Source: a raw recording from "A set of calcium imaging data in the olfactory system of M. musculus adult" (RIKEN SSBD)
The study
In vivo two-photon GCaMP imaging of the adult mouse olfactory system (sensory neuron cell bodies, their axon terminals in glomeruli, and mitral/tufted cells), comparing activity during nasal airflow and during odors at several dilutions.

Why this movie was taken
It is one recording of many, a full-field odor trial (limonene; 1:100 is inferred from the file name) in a living, tracheotomized mouse. GCaMP3 (brighter when calcium rises) reports mitral/tufted cells; that these are dendrites in glomeruli is inferred. Artificial sniffing, one cycle per 0.6 s, is also inferred. Both panels show the same 509 x 509 µm field, 1.99 µm per pixel. Left: fluorescence, fixed contrast. Right: dF/F against the mean of 48-53 s: black no change, red +30%, yellow +80%, white +150% or more, blue -25%, cyan -50%. 88 frames, 0.429 s apart, 3-frame running mean, cover 39.9 to 77.3 s of an 81 s recording. Stimulus times are not recorded; onset near 55 s is inferred from other trials, and offset is unknown. There is no motion or bleaching correction; sniffs are not resolved, and flicker or banding may be aliasing. It may be uneventful.

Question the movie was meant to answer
Does calcium signal in this field change around the inferred odor time, and if so where, when and in which direction?

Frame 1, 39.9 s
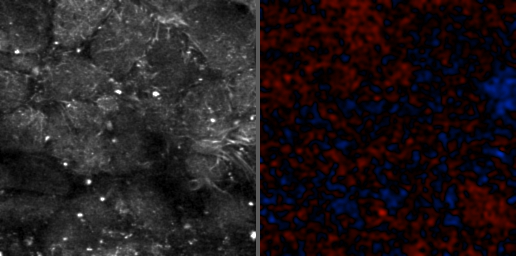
Mitral and tufted cells, the output neurons of the olfactory bulb, are at rest here apart from modest, local differences in calcium. The rounded, finely textured territories, about 100 µm wide and separated by darker gaps, fit glomeruli filled with their GCaMP3-labelled dendritic tufts. Bright fibres running between and into some of them are probably dendrites; the compact bright spots could be labelled debris or autofluorescence.

From other work, each glomerulus collects axons from sensory neurons expressing one odorant receptor. Their glutamate depolarizes the tufts and lets calcium in, while periglomerular and other interneurons inhibit both the axon terminals and the tufts. An odor can therefore raise calcium in some glomeruli and lower it in others. Airflow alone also drives sensory axons in about half of glomeruli (PMC13116878), so artificial sniffing, if running, may already drive part of the baseline. Limonene will test what odor adds.

Some 15 s before the inferred onset, most of the field shows only fine-grained noise around the reference. One glomerulus-sized patch near the thick fibre bundle sits about 10% below it, and a patch across the bundle and a broader distant area sit several percent above. Detector offset left in the baseline makes all such percentages underestimates. These coherent patches suggest wandering spontaneous or airflow-driven activity.

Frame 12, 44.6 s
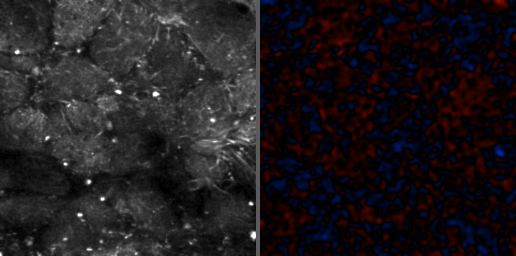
The mitral and tufted cell tufts are fluctuating glomerulus by glomerulus, still some 10 s before the inferred odor onset. One glomerulus-sized territory in the middle of the field rose from 42.5 s, and its strongest part stayed roughly 13-16% above reference through 43.8 s, while a round glomerulus near the top rose by under 10%. The territory between them dipped by about 5%, and all had faded into noise by 44.6 s. Earlier, the low patch near the fibre bundle vanished at 40.8 s, weakly returned at 41.6 s and was gone by 42.5 s. Another territory near the bundle rose briefly around 40.8 s.

Changes that reverse within a second or two and follow glomerular borders make bleaching or slow drift unlikely. Shared sensory input and electrical coupling among sister tufts, known from other work, could make a whole glomerulus fluctuate together. The neighbour's dip might reflect interglomerular inhibition, but one small coincidence cannot show it. If sniffing is running, undersampled airflow responses could produce similar slow swings, so odor responses must exceed or outlast this background.

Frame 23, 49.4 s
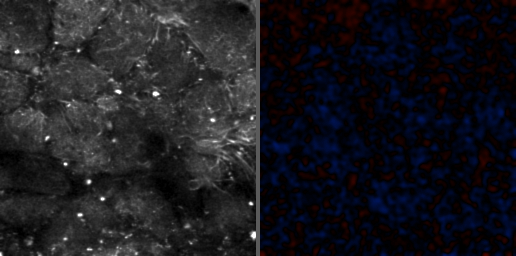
Mitral and tufted cell tufts are still active without the inferred odor, now as a sequence of glomerular rises followed by a shared fall. One glomerulus left of the field's centre rose at 46.3-46.8 s, about 7-9% above reference, with its edge set off by the quiet gap below it. A territory beside the fibre bundle rose more weakly at 46.8 s. A faint rise was widespread through 47.6 s, and by 48.5 s the strongest signal, about 10%, lay in the glomerulus just below the first. At 49.4 s most of the middle of the field was a percent or two below reference, while a patch at the upper edge stayed slightly above.

The separate peaks suggest input arriving glomerulus by glomerulus, and the broad swing suggests a common drive, perhaps airflow or brain state. Blood-volume changes or sniff aliasing could also contribute to the swing, whereas sideways tissue movement is too small to. Neighbours rose in succession here, so the earlier hint of interglomerular inhibition gains no support. Because 48.5 s falls inside the reference window, the later dip may partly be a return from that rise rather than suppression.

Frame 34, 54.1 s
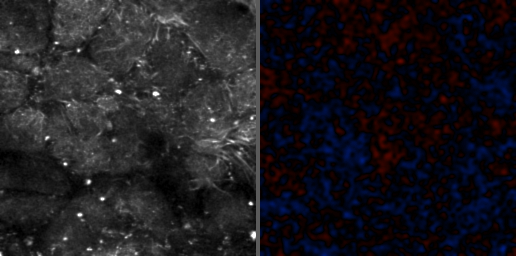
The mitral and tufted cell tufts stay in their resting, fluctuating state up to about a second before the inferred onset, with no sign yet of an odor response. The largest event is in a glomerulus left of the field's centre, which rose about 6-8% at 52.4-52.8 s and was slightly low by 53.6 s. A territory beside the dark central gap also rose by 52.4 s and was still about 5% above reference at 54.1 s. The brighter glomerulus next to it was a few percent below reference at 51.9-52.4 s, near reference at 53.2 s and low again at 54.1 s. Because its dip lapsed while the neighbour stayed high, the pairing is weak evidence for interglomerular inhibition. Independent wandering of sensory drive or tuft excitability would also explain it, and these changes are close to the noise.

The wider field was mostly low at 51.1 s and faintly raised by 53.2 s. At 50.2 and 51.9 s the changes formed horizontal bands crossing glomerular borders, which makes sniff or pulse aliasing more plausible than local neural activity for those swings.

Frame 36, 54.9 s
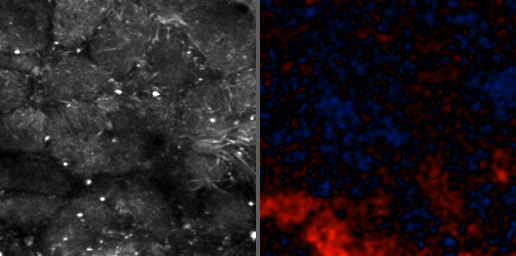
Mitral and tufted cell tufts in a group of glomeruli now take up calcium together, probably the first sign of the limonene response. At 54.5 s these territories were near reference. By 54.9 s two adjoining glomeruli beyond the dark gap had risen about 15%, to 25% in places, with a weaker rise below the fibre bundle and about 15% in a small patch at its far end. Parts of the same scan lines stayed flat or low, so a uniform band artefact cannot explain it.

Sensory axons whose receptors bind limonene probably released glutamate onto these tufts, opening routes for calcium entry. The running mean dilutes the step and brings it forward by a frame. Only the later-scanned part of the field responds, and in two repeat limonene trials of the same field the border falls lower still, as expected if odor arrived mid-scan at slightly different moments. Glomeruli scanned earlier could not yet show it, so their silence is not evidence of selectivity.

The dim central territory lost its earlier small rise. The faint dips near it and in a territory at the field's edge could be inhibition, but they match earlier fluctuations. Persistence will separate odor drive from spontaneous activity.

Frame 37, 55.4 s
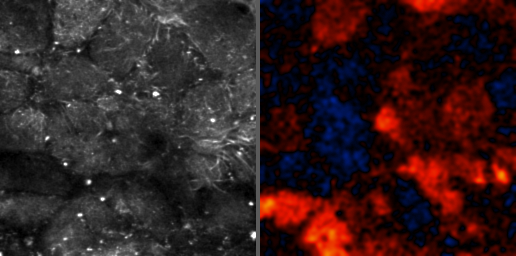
The limonene response is probably now spreading and strengthening among mitral and tufted cell tufts. The two glomeruli beyond the dark gap climbed from about 15% to 30-35% above reference, and the tufts below the fibre bundle and at its far end also rose, the latter to nearly 40%. New calcium rises appear in a small territory above the dark central gap, about 35%, in a patch at the upper edge, about 20%, and more weakly, about 10%, in two large round glomeruli. The upper territories joining one frame later supports odor arriving mid-scan, though slower recruitment is possible.

Unequal rises that follow glomerular borders suggest receptor-specific drive: sensory axons that bind limonene well would release more glutamate. The dim territory beside the gap stays near reference.

The glomerulus left of centre now dips more coherently, by about 5%. Interneurons recruited by active neighbours could be suppressing those tufts, or their sensory drive could have fallen, but this remains within earlier fluctuations, and a rise there during the reference window would exaggerate it slightly.

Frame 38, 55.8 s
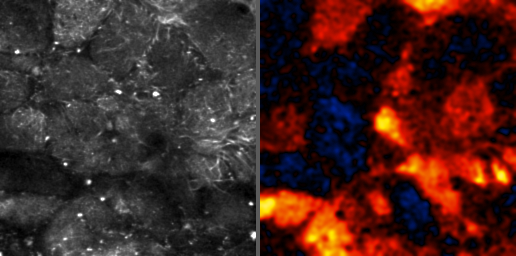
Mitral and tufted cell tufts are deepening their calcium response in the same glomeruli, so limonene drive is now more likely than a spontaneous fluctuation. The small territory above the dark central gap roughly doubled its rise to about 75%, nearly five times the largest pre-odor swing. The two glomeruli beyond the lower gap average 50-57%, with parts above 70%, and the upper-edge patch about 45%, while the large round glomeruli reach only about 20%. This grading fits receptor-specific sensory input.

At the far end of the fibre bundle, the strongest rise, nearly 70%, follows narrow processes that also brighten in raw fluorescence, so calcium probably rises within dendrites there. The near-linear climb could be one abrupt entry of calcium smeared by the running mean; further growth would point to accumulation.

A dim territory bordering the active tufts below the bundle has become more evenly low, about 8% below reference. Interneuron-mediated inhibition is possible, but the dip left of centre did not deepen.

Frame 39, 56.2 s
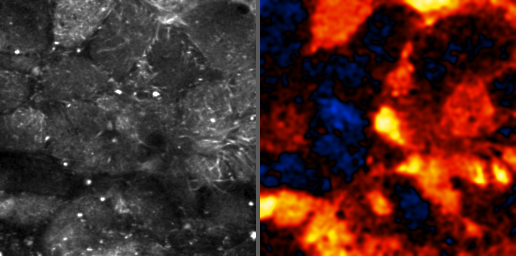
Calcium is still climbing in the upper glomeruli's tufts but has nearly levelled off in the lower ones, which responded a frame earlier. The large round glomerulus near the top rose from about 20% to 40% above reference and the one beside the fibre bundle from 18% to 25%, while the small territory above the dark central gap passed 100%. The two glomeruli beyond the lower gap changed less, ending near 60%. Both groups thus follow similar three-frame ramps offset by one frame, as expected if limonene drove an abrupt calcium entry mid-scan and the running mean smeared it. Growth in this frame alone therefore does not show accumulation, as the last note suggested it might; a plateau in the upper group next would favour the abrupt step.

A compact bright spot inside one round glomerulus rises less than the surrounding tufts, which fits debris or autofluorescence. Left of centre, the dip stays near 5%, and the dip below the bundle shrinks slightly, so inhibition remains unproven.

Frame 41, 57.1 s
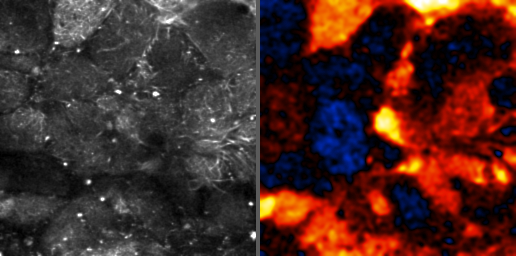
Mitral and tufted cell tufts in different glomeruli now follow diverging time courses. The round glomerulus near the top rose further, to about 53% above reference, while the one beside the fibre bundle eased from 25% to about 21%. Tufts below the bundle fell from 40% to 27% and one of the lower glomeruli from 62% to 41%, yet the small central territory held above 110% and the upper-edge patch climbed to nearly 100%. Scan timing cannot explain this, since tufts on the same lines behaved differently, so the single smeared step proposed earlier is not enough. Sensory drive adapting at different rates, or inhibition curbing some tufts, could explain the split; in other bulbs, glutamate release onto the tufts itself adapts differently from glomerulus to glomerulus (PMC8059884).

The dip left of centre now fills a glomerulus-shaped territory, roughly 10% below reference and already beyond any pre-odor low there. In two repeat limonene trials the same territory dips in this period, so the fall is probably odor-driven. Interneurons could be inhibiting these tufts or their sensory terminals, or ongoing glutamate release could have dropped. The reference-window rise there is too small to account for it.

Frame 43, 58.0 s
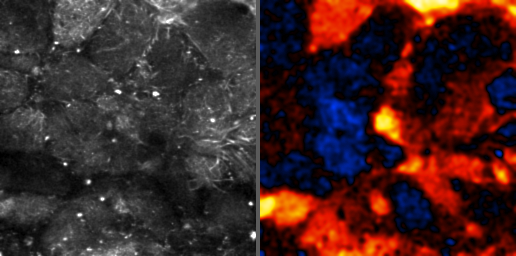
Calcium is now falling in nearly all the mitral and tufted cell tufts limonene excited, at different rates. The round glomerulus near the top slipped from about 53% to 34% above reference, and the one beside the fibre bundle from about 21% to 12%. Part of their divergence at 57.1 s was therefore a later peak, not lasting drive. The small central territory eased from about 110% to 90% and the upper-edge patch from 97% to 85%, so both keep most of their response. Sustained calcium entry probably maintains these tufts, while sensory adaptation or inhibition weakens the others; uneven loss argues against odor offset alone.

Left of centre, the dip persists near 10% and spreads into the glomerulus above. Low territories beside and below the bundle become more coherent, and the dim territory beside the central gap falls below reference. Interglomerular inhibition or reduced sensory drive fits, but a mild common swing or blood-volume dimming could add to it. Dimming alone would not spare the strongest responders.

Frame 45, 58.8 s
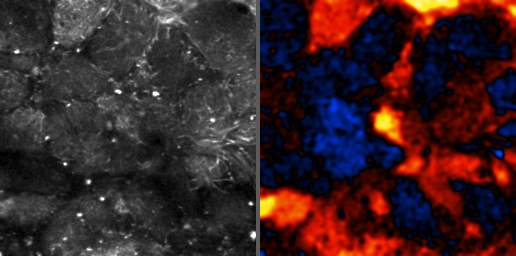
The mitral and tufted cell response is decaying slowly and unevenly, nearly four seconds after the inferred onset. Calcium in the round glomerulus beside the fibre bundle eased from about 12% to 8% above reference, and the tufts below the bundle and along the adjoining dark gap also lost signal. The small central territory held near 87-90%, and the round glomerulus near the top nearly stopped falling at just over 30%. Such different rates suggest that sensory drive continues in some glomeruli while adaptation or inhibition reduces it in others; residual calcium and GCaMP3's slow decay could prolong the tails.

Left of centre, the dip persists with little deepening, near 11%, while the dim territory beside the central gap falls to about 10% below reference and low signal becomes more continuous near the upper edge and below the bundle. Persistence and glomerular borders favour a sustained loss of drive or interneuron-mediated inhibition; the faintest new lows could reflect a small shared swing or blood-volume dimming. The low signal near the left-hand dark gap weakened instead, so suppression is not deepening everywhere.

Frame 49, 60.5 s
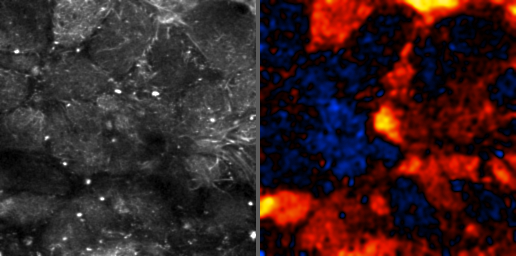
The mitral and tufted cell response is relaxing slowly, and even its most persistent members are now giving way. The small central territory slipped from about 87% to 67% above reference by 59.7 s and then levelled off near 69%, and the upper-edge patch fell from 73% to 64%. The tufts below the fibre bundle and in the lower-edge patch held instead, and the round glomerulus near the top lost only a few percent. Continued limonene drive, partly adapted, probably sustains these tufts, since a response lasting over five seconds is hard to explain by GCaMP3's slow decay alone.

The dip left of centre held through 60.1 s, then became slightly shallower and patchier at 60.5 s, about 7-9%, and low territories near the upper edge also weakened. Interneurons receiving less excitation might be releasing those tufts. However, the round glomerulus beside the bundle recovered slightly, so a small shared upward swing or an aliased sniff response could explain both. The dip's survival still favours sustained suppression over passing fluctuation.

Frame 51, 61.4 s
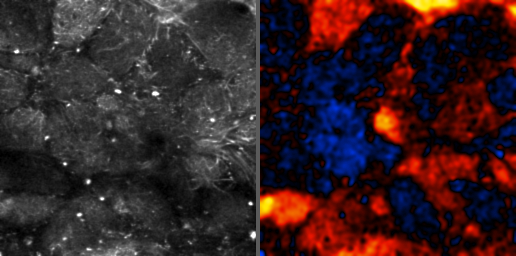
The mitral and tufted cell response keeps waning unevenly, about six seconds after the inferred onset. Calcium in the small central territory fell at both steps, from about 69% to 58% above reference, and the weaker tufts just above it also faded, from 25% to 14%. The round glomerulus near the top and the lower-edge patch barely changed, so limonene drive probably continues there while adaptation or inhibition weakens other tufts. Reduced firing of the sensory axons is a likely cause, since habituation to prolonged odor in other anesthetized mice arose in the periphery (PMC4585128). An odor already switched off, with tufts decaying at different rates, is less likely but possible.

Left of centre, the dip changed little at 61.0 s, then became deeper and more even by 61.4 s, about 10-13%. This argues against the release from inhibition suggested at 60.5 s, which was probably a brief fluctuation. Sustained interneuron-mediated inhibition or reduced sensory drive still fits. The dim territory beside the central gap stays equally low, so the suppression is not confined to one glomerulus; a small shared swing or blood-volume dimming may add to it.

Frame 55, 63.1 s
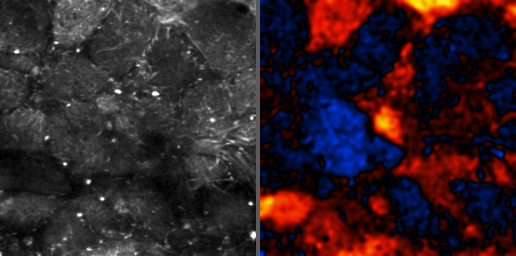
Limonene drive probably still reaches the most persistent mitral and tufted cell tufts, about eight seconds after the inferred onset. Calcium in the small central territory drifted to about 49% above reference by 62.3 s, then recovered to about 60% by 63.1 s, which passive decay after odor offset would not produce, although one rise could be a fluctuation. The round glomerulus near the top likewise dipped to 17% and recovered to 25%, whereas the one beside the fibre bundle faded to about 5%. The left-hand glomerulus beyond the lower gap has been rippling every 1.5 s or so, the period at which a 0.6 s sniff would appear when sampled at this frame rate. Its last fall, and perhaps that of the tufts below the bundle, therefore probably reflects sniff aliasing.

Left of centre, the dip became more even and sharply bordered, at about 13-15% below reference, while the glomerulus above it stayed only slightly low. This separation makes a shared swing or blood-volume dimming a poor explanation for the core dip and favours sustained, glomerulus-specific suppression. In other bulbs, falls in tuft calcium nearly always accompany reduced glutamate release (PMC8059884), so lost excitatory drive is at least as likely as direct inhibition of the tufts.

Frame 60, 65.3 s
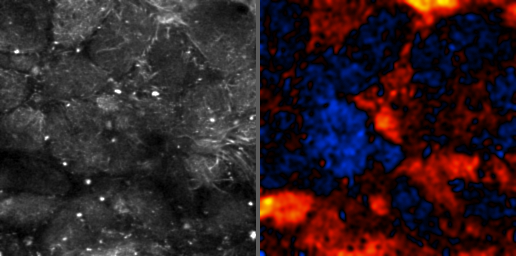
The mitral and tufted cell response is weakening again in the upper tufts it occupied longest, while part of the lower group holds or recovers. Calcium in the small central territory peaked near 63% above reference at 63.5 s and then fell at every step, to about 40%. The round glomerulus near the top faded from roughly 20-25% to 12%. The recovery at 63.1 s was therefore brief and is weaker evidence for continuing limonene drive than that note suggested.

Tufts below the fibre bundle regained signal by 65.3 s, the lower-edge patch stayed near 30% and the upper-edge patch near 50%. Odor offset with uniform passive decay would not explain this mixture. Adaptation at different rates in different glomeruli fits better, although the lower tufts' regain is partly the 1.5 s ripple expected from undersampled sniffs.

Left of centre, the dip persists at a similar depth, 11-15%, but is patchier. Sustained suppression, by interneurons or by reduced sensory drive, still fits, with a small shared swing possibly contributing.

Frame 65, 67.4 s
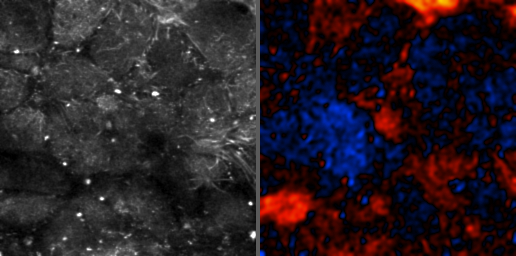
Mitral and tufted cell tufts in several excited glomeruli now lose calcium nearly together, so limonene drive is probably ending, about 12 s after the inferred onset. Through 66.6 s the response mostly held, and the round glomerulus near the top partly recovered. At 67.0 s the tufts along the lower edge fell from about 30% to 17%. By 67.4 s the small central territory had fallen from about 37% to 23% above reference, and tufts beside the fibre bundle also dropped.

Glomeruli that had adapted at different rates falling in step suggests withdrawal of a shared input. The lower edge leading by about a frame resembles the onset and fits an offset arriving mid-scan. In two repeat limonene trials the same edge begins to fall at 67.0 s, or by 67.4 s, and the rest follows, which points to a timed odor offset rather than a chance downward swing.

Left of centre, the dip persists near 10% while its dim neighbour's low signal eases slightly. Suppression may briefly outlast the drive, as GCaMP3 and the running mean would make it appear to.

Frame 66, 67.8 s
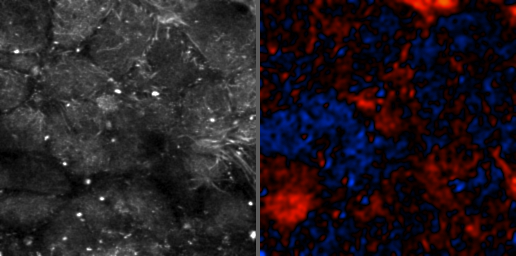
Limonene drive is being withdrawn, most likely, because calcium keeps falling across mitral and tufted cell tufts that had responded in different ways. The small central territory dropped again, from about 23% to 12% above reference. The left-hand glomerulus beyond the lower gap fell to about 20%, the upper-edge patch went from 40% to 25%, and the lower-edge tufts are now at reference. The running mean and GCaMP3's slow decay would stretch an abrupt loss of sensory input over several frames.

Left of centre, the dip moved the opposite way, shrinking from about 10% to 4% and breaking up through its core. A shared downward swing would have deepened it, so that explanation loses ground. Release from interneuron inhibition, or a return of ongoing sensory drive, would fit, and either would mean that suppression ends with the odor. However, the territory beside it toward the field's edge became slightly lower, and the dip has turned patchy before, so release needs to persist. A gain of nearly 10% in the dim tissue of the left-hand gap, and a smaller one just above the central territory, show that the decline is not uniform.

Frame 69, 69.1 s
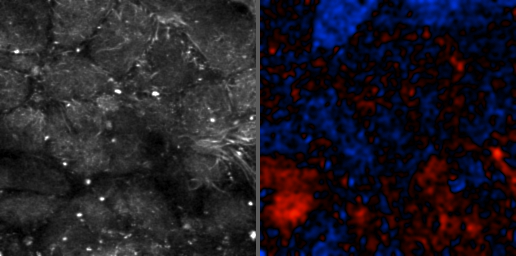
Limonene drive has probably stopped, and most of the mitral and tufted cell response is ending. The small central territory and the tufts just above it reached reference by 68.3 s. The upper-edge patch fell on the same schedule, from 25% to near zero at 68.3 s, and then overshot to about 10% below reference. The bright glomerulus beside it fell to about 12% below reference by 68.7 s and stayed there.

The sharp borders of these two lows fit tuft inhibition, or loss of airflow-driven input from sensory neurons still adapted by the odor. Both recur at the same places and times in two repeat limonene trials, and the tissue moves by less than a micrometre, so drift or chance aliasing is a poor explanation.

The dip left of centre stayed shallow, supporting its release. However, the left-hand glomerulus beyond the lower gap held about 25% above reference, the tufts below the bundle kept about 5-10%, and the dim gap tissue above that glomerulus rose to about 13%, a rise that also follows offset in the repeats. Lingering odor, slow sensory decay or prolonged tuft excitation could sustain the first two, while the gap tissue may be responding to offset itself.

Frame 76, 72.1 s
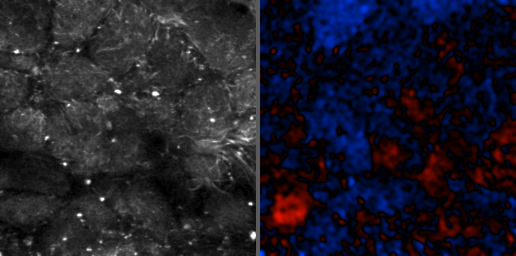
Mitral and tufted cell tufts are returning to resting fluctuation, with one conspicuous holdout. Calcium in the core of the left-hand glomerulus beyond the lower gap stayed about 23-29% above reference through 71.7 s and eased to 18% by 72.1 s, while dim tissue above it faded almost to reference. Tufts below the fibre bundle also weakened. If odor has ended, such persistence outlasts simple GCaMP3 decay; it returns in both repeat trials, and in other bulbs glutamate release onto tufts can decline slowly after odor offset (PMC8059884), so lingering sensory input is a leading explanation.

The dip left of centre faded until 70.0 s but returned from 70.4 s and by 72.1 s was about 7% deep and had spread toward the glomerulus below, so the release inferred earlier was incomplete. The dim territory beside the dark central gap, which had been about 10% low during odor, rose to about 8-10% above reference from 70.9 s. The same low and later rise occur in both repeats, suggesting rebound after suppression rather than independent wandering. The low glomerulus near the upper edge remains 12-16% below reference.

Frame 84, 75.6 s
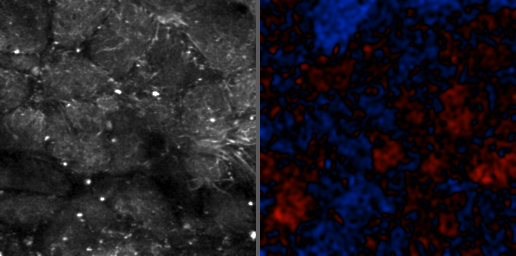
Mitral and tufted cell tufts are back mostly to spontaneous or airflow-driven fluctuation, with the last strong limonene-associated signal now weakening. Calcium in the left-hand glomerulus beyond the lower gap fell gradually, from about 22% above reference at 73.0 s to 15% by 73.9 s and 10% by 75.6 s, becoming patchier. A slow, continuous decline suggests that lingering sensory input or prolonged tuft excitability is finally fading.

The dip left of centre was again coherent at 73.4 s but largely dissolved by 75.6 s, while the glomerulus beyond the gap below stayed about 7% low. The dim central territory was weakest at 73.4 s, when the wider dip was strong, and brightest at 75.2 s, when its neighbour was low again. Such inconsistent pairing favours independent wandering over simple reciprocal inhibition for these moment-to-moment changes. New rises of about 10% beside the fibre bundle fit that too.

The upper-edge glomerulus remains about 11-13% low, with little recovery eight seconds after the odor response ended; prolonged suppression or lost input remains possible.

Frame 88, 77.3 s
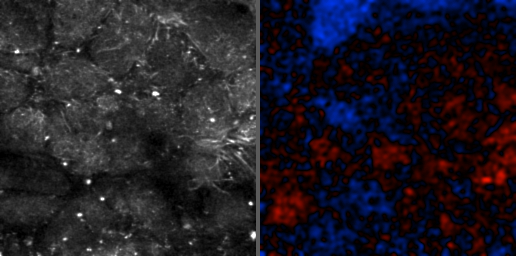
Mitral and tufted cell tufts end the movie in resting fluctuation, with a fading remnant of the limonene-associated rise. Calcium in the left-hand glomerulus beyond the lower gap rebounded briefly to 15% at 76.0 s, then eased to about 12% above reference, an unevenness that its sniff-period ripple could explain while weak input or excitability lingers.

The dip left of centre re-formed by 76.4 s, about 10% deep, and spread downward while the dim central territory weakened. By 77.3 s that territory had recovered, the lower part of the dip had returned to reference, and only its upper core stayed low. Neighbours moving together, as at 73.4 s, suggest a shared swing more than reciprocal inhibition. These late dips are brief, whereas the dip during odor was deeper and lasted about 10 s, so they weaken the case for suppression by odor only slightly. Tufts and fibres at the bundle also rose.

The upper-edge glomerulus sat about 11-15% below reference, with no recovery, and the low strip along that edge is the former upper-edge patch, still nearly 10% low. Tissue displacement has been shrinking since offset and the same two lows end both repeat trials, so a local loss of activity is more likely than drift.

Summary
Mitral and tufted cells send dendritic tufts into glomeruli, where, from other work, sensory axons excite them and interneurons restrain them. GCaMP3 here reports their calcium, though dendritic identity is inferred.

From 39.9 to 54.5 s the tufts fluctuated glomerulus by glomerulus, by no more than about 16% of reference. At 54.9-55.4 s calcium rose together in a subset: two glomeruli beyond the lower gap, tufts below the fibre bundle, a small central territory, an upper-edge patch and two large round glomeruli. The central territory passed 100% at 56.2 s. The glomerulus left of centre meanwhile fell about 10%.

Responses then waned at different rates, probably through sensory adaptation or inhibition under continuing limonene drive. A nearly joint fall at 67.0-68.7 s marks the probable odor offset, about 12 s after onset. One lower glomerulus kept about 25% and faded slowly to 12%, while the round glomerulus near the top and the upper-edge patch fell below reference. Most other tufts returned to fluctuation.

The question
Yes. Calcium changes at the inferred onset, in both directions. Rises begin at 54.9 s below and 55.4 s above, a step explained by odor arriving mid-scan; they far exceed pre-odor swings by 55.8 s and follow glomerular borders. They peak at 56-57 s, and the most persistent last about 12 s (55.4, 58.8 and 67.4 s frames).

The decrease left of centre averages 11% from 57.1 to 67.0 s, beyond any pre-odor low, and shrinks at offset. Shallower, briefer dips return later.

Two repeat limonene trials of this field reproduce the rises, the decrease and the offset at nearly the same times, so the changes are locked to the trial. Stimulus times are unrecorded and no airflow-only trial was available, so limonene itself, rather than another timed change in the air stream, is inferred.

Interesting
1. The round glomerulus near the top, excited by about 53% at 57.1 s, fell about 12% below reference by 68.7 s and stayed low at 77.3 s; the upper-edge patch did much the same. Both repeats show it and the tissue moves less than a micrometre, so I am confident that it is real. Post-odor inhibition or lost airflow-driven input from adapted sensory axons could cause it; switching airflow off, or imaging the axons, would separate them.

2. One lower glomerulus still held 20-25% some five seconds after the others had fallen, in all three trials. It also ripples every 1.5 s, as an undersampled 0.6 s sniff would, before, during and after odor. Slowly declining glutamate release, seen after odor elsewhere (PMC8059884), or prolonged tuft excitability could sustain it. Imaging sensory terminals alongside tufts, with recorded offset, would decide.

3. The glomerulus left of centre and a dim territory beside it were suppressed during odor in all three trials, and the dim one rebounded to about 10% afterwards. Elsewhere such falls usually accompany reduced glutamate release (PMC8059884), so lost excitatory drive is at least as likely as direct inhibition of the tufts. Glutamate imaging and local GABA receptor block would test this.

